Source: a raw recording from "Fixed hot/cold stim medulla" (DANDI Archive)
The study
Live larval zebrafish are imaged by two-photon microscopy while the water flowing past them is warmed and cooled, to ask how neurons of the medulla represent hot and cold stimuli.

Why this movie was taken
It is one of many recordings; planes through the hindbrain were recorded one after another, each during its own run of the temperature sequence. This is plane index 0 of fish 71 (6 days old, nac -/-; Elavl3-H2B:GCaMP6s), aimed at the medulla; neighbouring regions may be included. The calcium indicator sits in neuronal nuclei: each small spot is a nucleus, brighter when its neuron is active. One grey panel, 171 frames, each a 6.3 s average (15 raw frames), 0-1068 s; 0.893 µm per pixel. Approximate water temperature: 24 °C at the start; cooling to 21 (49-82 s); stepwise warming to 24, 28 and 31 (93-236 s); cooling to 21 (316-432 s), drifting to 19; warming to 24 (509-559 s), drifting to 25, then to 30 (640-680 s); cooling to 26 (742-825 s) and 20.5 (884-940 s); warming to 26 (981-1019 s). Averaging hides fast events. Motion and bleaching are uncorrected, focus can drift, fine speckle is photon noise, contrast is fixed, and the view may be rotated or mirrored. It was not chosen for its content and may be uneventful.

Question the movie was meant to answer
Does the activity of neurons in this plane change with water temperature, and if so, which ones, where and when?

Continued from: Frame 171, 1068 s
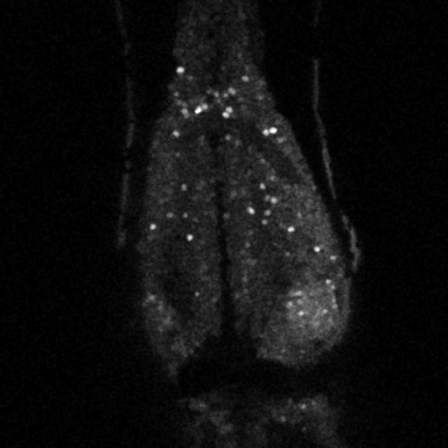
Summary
Hindbrain neurons combine thermal input with ongoing activity and motor drive, and nuclear GCaMP6s reports their calcium with seconds of lag. At constant 24 °C, sparse neurons turned over, and a bilateral bout at 25 s recruited the longitudinal bands and caudal hindbrain as caudal tissue narrowed, probably a swim or struggle. Similar bouts, some weak, recurred at 138-314 s, 547-559, 628, 653, 735, 760, 1030 and 1055 s. None was seen between 320 and 540 s or between 766 and 1024 s, spans dominated by cooling and cold.

Slower changes accompanied temperature. The rostrolateral lobe and cells across the rostral gap became active in deep cooling (88, 390-440 and 905-924 s), with a cluster medial to the lobe joining fully in the two longer coolings. Warming quieted most of them. A caudolateral group built up during cooling from 30-31 °C (333-427 and 773-898 s) and briefly at 57-69 s. The lobe also fired dense volleys in steady cold (503 s) and steady warmth (710 s), so temperature was only one of its drives. The brain itself slid a few micrometres rostrally during cooling and caudally during warming, up to about 8 µm at 1005-1018 s.

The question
Yes at the population level, with limits. Deep cooling recruited the lobe and cells across the gap three times. In a deeper plane of this fish and in two other larvae, rostrolateral tissue on both sides also brightened in the cold, which supports a real response. The caudolateral group built up in all three coolings, was silent at 24-25 °C after rewarming (559-640 s), and thinned in deep cold. It may report cooling from warmth, with adaptation or cold suppression. Bouts clustered in warming and warmth, more than chance timing would easily give, but the margin is modest, bouts at 25 and 628 s needed no warming, and the deeper plane showed a large bilateral burst in cold. A midline-side neuron was lost on warming from both long cold holds, yet also near 21 °C at 88 s, so it is not a simple cold signal. A warm-related signal near the cleft's caudal end is weakest, because tissue drift alone could expose those nuclei. Single-cell tuning remains unproven.

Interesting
1. Lobe neurons fire near-synchronous volleys without strong band activity (503 and 710 s). Recurrent excitation or shared input could drive them, possibly in cerebellar granule cells. The volleys are clear, but cell identity is not. They look one-sided here; since both sides respond in the deeper plane, that is probably the tilt of this plane. Granule-cell markers, volumetric imaging of both lobes and long recordings at constant temperature would test this.

2. Neurons along the lobe's caudal border often brighten one frame after bouts (151, 188, 635, 660 and 741 s), suggesting sensory feedback or a motor-command copy. Confidence is moderate: the order exceeds chance across bouts, but several, including 276 and 1030 s, lack it, and tissue returning to plane contributes. Faster imaging with tail recording, comparing intact and paralysed fish, would separate the two.

3. The same water temperature gives different caudolateral activity depending on history: bright near 24.5-26 °C after cooling from 30 °C (825-884 s), dark at 24-25 °C after rewarming from 19 °C (559-640 s). The brain lay near the same position when the group was bright (848-898 s) and dim (465 and 748 s), so drift alone is unlikely. These cells could hold a memory of recent warmth or report a slow fall. Confidence is moderate, with only three coolings. Repeated steps to one temperature from above and below, with volumetric motion correction, would test this.

